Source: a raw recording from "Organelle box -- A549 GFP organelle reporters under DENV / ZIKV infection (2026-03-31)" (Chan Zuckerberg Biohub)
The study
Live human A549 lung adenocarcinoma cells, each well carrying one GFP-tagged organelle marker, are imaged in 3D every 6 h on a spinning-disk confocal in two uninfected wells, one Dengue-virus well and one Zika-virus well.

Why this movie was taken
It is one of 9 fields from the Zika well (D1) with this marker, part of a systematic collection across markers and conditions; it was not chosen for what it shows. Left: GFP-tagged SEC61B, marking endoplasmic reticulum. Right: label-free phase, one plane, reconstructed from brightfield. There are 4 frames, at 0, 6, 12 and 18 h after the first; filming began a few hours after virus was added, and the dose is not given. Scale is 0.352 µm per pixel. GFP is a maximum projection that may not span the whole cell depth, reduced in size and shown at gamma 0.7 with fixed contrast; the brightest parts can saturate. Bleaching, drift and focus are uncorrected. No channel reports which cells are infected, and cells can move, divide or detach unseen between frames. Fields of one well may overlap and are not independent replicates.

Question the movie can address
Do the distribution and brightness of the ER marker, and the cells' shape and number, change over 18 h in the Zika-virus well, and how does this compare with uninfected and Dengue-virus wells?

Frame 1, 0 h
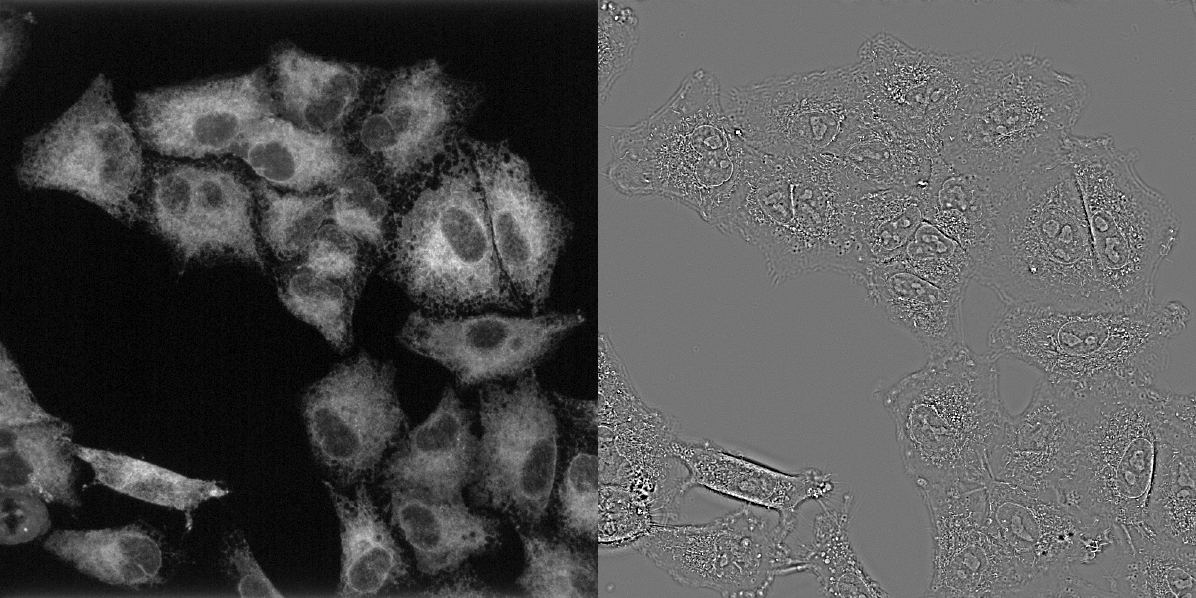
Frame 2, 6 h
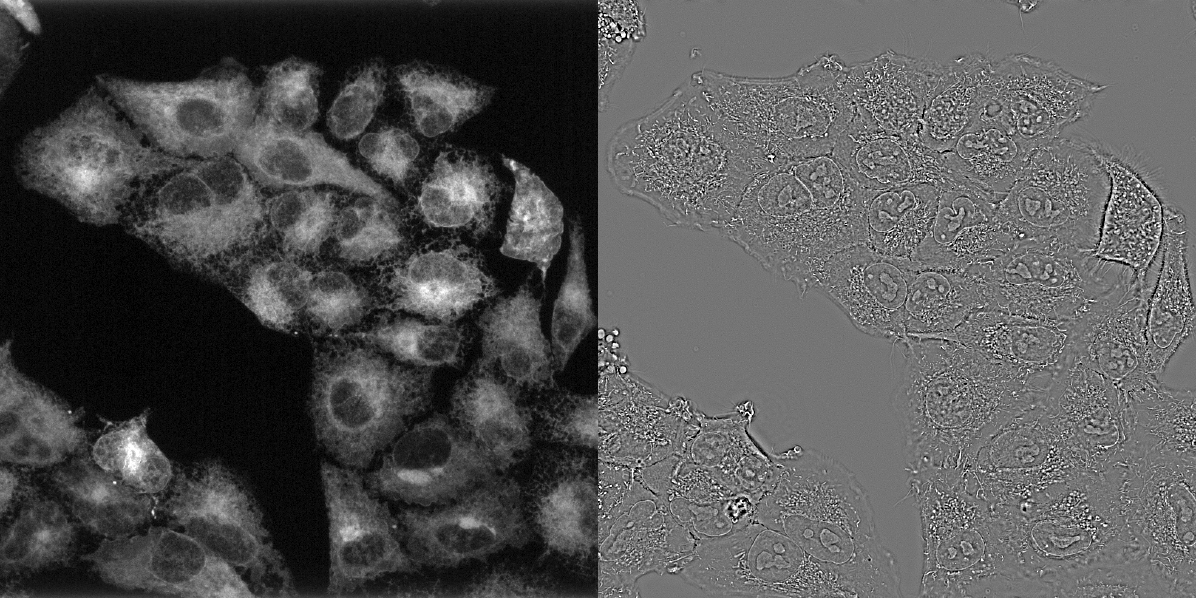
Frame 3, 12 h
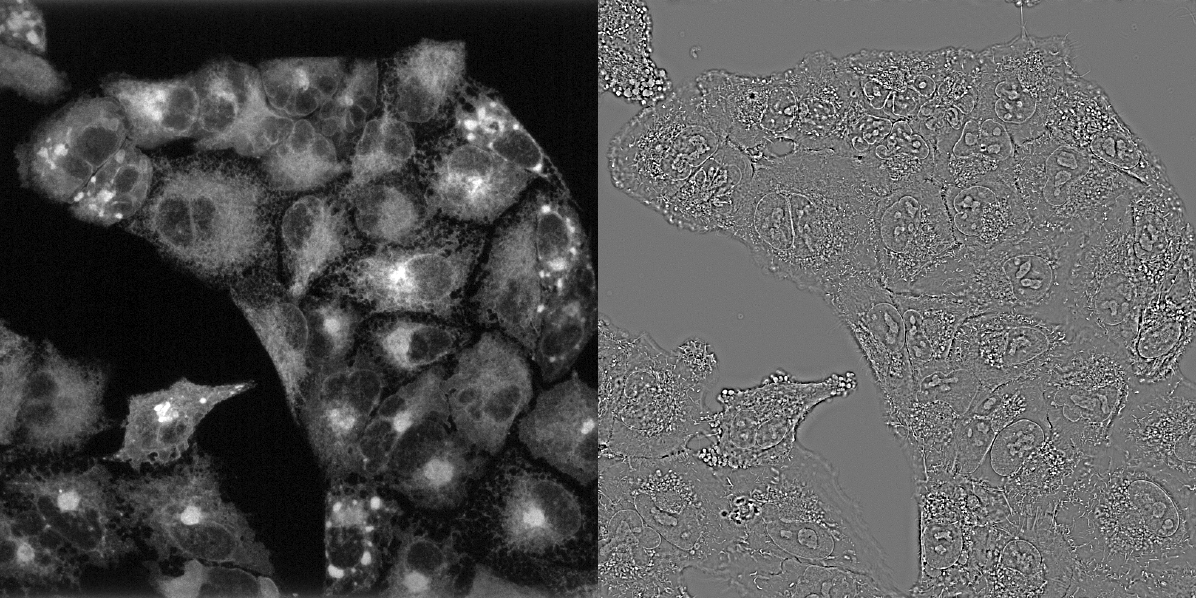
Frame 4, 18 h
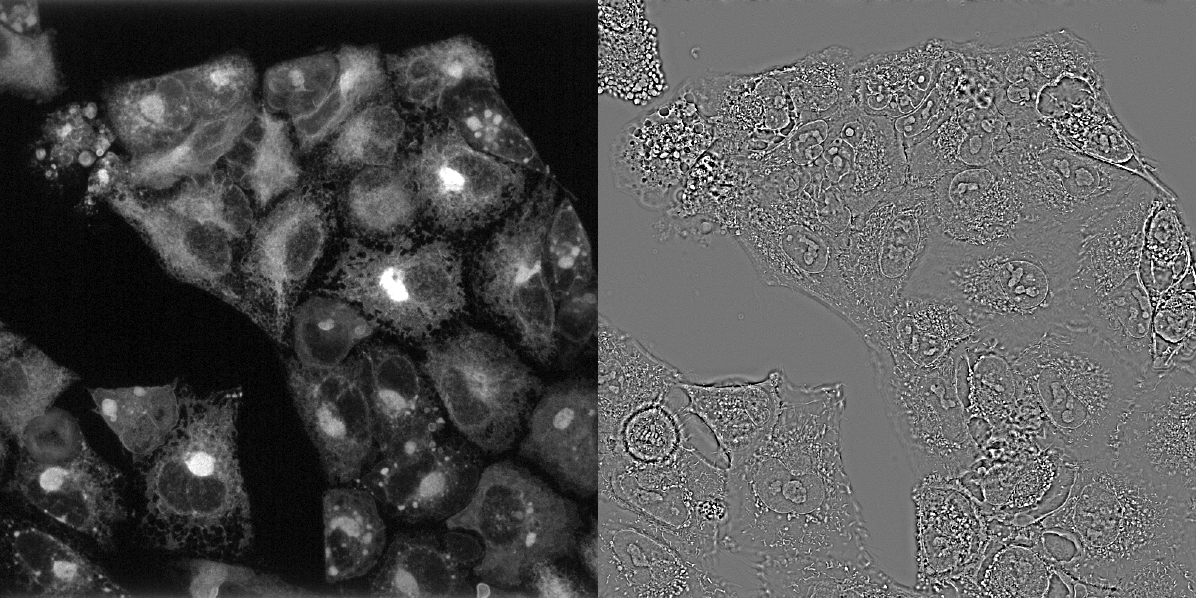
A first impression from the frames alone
A second class of juxtanuclear ER body: small, smooth-edged and dimmer, in a cell whose network has become haze; in one cell it seems to shrink while neighbouring bodies grow. Frames: at 12 h a cell here holds a bright, soft-edged patch beside its nucleus. At 18 h a rounded cell in nearly the same place holds a smaller, dimmer, sharply bounded oval in an almost featureless SEC61B haze, plus another small body at its margin. In the same interval the two neighbours' bodies grew, became brighter and kept jagged edges continuous with a lacy network. Inference: this may be a later stage in which the body disconnects from a collapsed network, or a different structure such as stacked or crystalloid membrane. A replaced cell, or a thick cell blurring its network, could look alike.

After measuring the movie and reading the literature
Bright ER bodies shrink as network turns hazy
In two securely matched cells of a Dengue well, and probably in three cells of a Zika well, a bright clump of ER marker beside the nucleus shrank to a small remnant within six hours; in the two secure cells the lacy ER also turned to an even haze while the projected glow stayed the same.

What is missing first: no channel marks infection, no z-stack or intermediate frames are available, and no continuity test exists. The cause is therefore untested, and the claim covers only counted cells.

The first reader noticed a small, smooth, dim ER body in a hazy Zika-well cell beside neighbours whose bodies grew. The body did shrink (25 to 12.6 µm²), dim and sharpen, and both neighbours' bodies doubled in area. Two parts are not confirmed. The target's texture measure did not fall, and the neighbours' bodies became more compact rather than keeping jagged edges. The target rounded and its identity is only probable.

The best evidence is in the Dengue well. Two cells in DENV_6 are matched between 12 and 18 h by their nucleoli. Each goes from a lacy network with a large juxtanuclear mass to an even haze with a tiny remnant. The masses fell from 75 to 8.7 and from 42 to 5.5 µm²; the share of signal in bright structures fell from 60% and 28% to 3%; projected GFP changed by no more than about 2%. Three Zika-well cells probably lost body area too, including the target, but only one has a trustworthy fall in texture.

Could the projection make this? In part. A maximum projection can hide a network in a thicker cell, and its summed signal is not total fluorescence, so equal sums fit redistribution without proving conservation. Saturation slightly lowers cell A's 12 h sum. Projection alone does not readily explain the loss of a bright mass in a cell of similar area with sharp phase detail. Six-hour sampling hides the path.

Specificity is limited. By eye, hazy cells with compact bodies occur in all four infected-well fields and in neither uninfected field. A strict detector gave 23 frame-hits against 2, but per compact body this is 3.8% against 1.4%, and a looser detector and whole-field texture were not specific. Each virus has one well here.

Against a one-way sequence, one Zika-well cell may regain a lacy network and large mass, another's inclusion grows while hazy, and two cells only grew. The reader's first idea, a later stage, is better supported than a second class, but not established for the target. Haze may be fine ER vesicles or freed reporter; the nucleus stays dark either way.

The nearest paper opened, PMC10754076, describes ER clusters growing and converging into perinuclear replication compartments. What is left as new is later loss of such a mass into haze; I found no report of it in a limited search with partial reading. Imaging every 10 min in 3D, a luminal marker, bleaching, and dsRNA staining with EM would decide.

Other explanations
1) Separate structure (stacked, crystalloid or OSER-like membrane): 15% for the target. For: smooth oval, rimmed or lobed inclusions growing in hazy ZIKV_7 cell P. Against: in A and B a large mass is followed at the same site by a compact remnant. No EM, so not excluded.
2) Replaced cell: about 15% for the target, possible for H and L; very unlikely for A and B, matched by nucleoli.
3) Thickening that hides the network in a maximum projection: plausible in the rounded target. For A and B unlikely but not excluded: area and phase detail are kept, but thickness was not measured, and thickening alone would not remove the bright mass.
4) Focus, bleaching, display: unlikely, since lacy and hazy cells share one frame and projected GFP is level in A and B.
5) Mitosis: nuclei and nucleoli present; unlikely.
6) Dim uniform low-expressing cells: exist at 0 h and in uninfected fields; they lack compact bodies and show little nuclear exclusion by eye.
7) General stress or early death, or reporter overexpression: not excluded as the trigger.

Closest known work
PMC10754076 (nearest; opened, partly read). Live SIM of ZIKV-infected HeLa cells with an ER marker: ER clusters arise, grow, merge and converge into perinuclear main replication compartments by about 28 hpi; DENV also makes them. Same: growing juxtanuclear ER masses. Differs, and left as new: loss of the central mass, with the network turning to haze. In the part read, the clusters that disappear are mostly those outside the centre.
PMC7708840 (opened, passages). STED of Sec61β-GFP U87 cells, ZIKV 48 h, fixed: dense central ER crescent overlapping dsRNA; no collapse in the passages seen.
PMC9640912 (opened by term search, no match; not read). Live ER reporter for DENV; could contain something relevant.
PMC2668765 (not opened, abstract opening only). Reversible ER fission in neurons after glutamate: precedent for a rapid network change.

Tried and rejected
Whole-field texture: went against a simple infected/uninfected difference, as uninfected fields have as much or more smooth area. Loose body detector: small bodies in smooth surround also in uninfected fields (8 and 6 at 18 h, against 9, 25, 6 and 15 in infected); not specific. Strict detector: weak per body, misses the target and cell B. Nuclear-rim contrast: fell in A (1.29 to 1.10), B (1.25 to 1.08) and H (1.26 to 1.15), rose in the target (1.05 to 1.16), and the two uninfected nuclei gave 1.00 and 1.28, so not discriminating. Nucleus/outside ratio was unchanged, giving no sign of release into the nucleus. Patch values on thin lamella (A at 12 h, L at 6 h) and ZIKV_7 P's 6 h point (not a body) are not used. Dropped: that haze always ends in death, and that thickening is refuted.

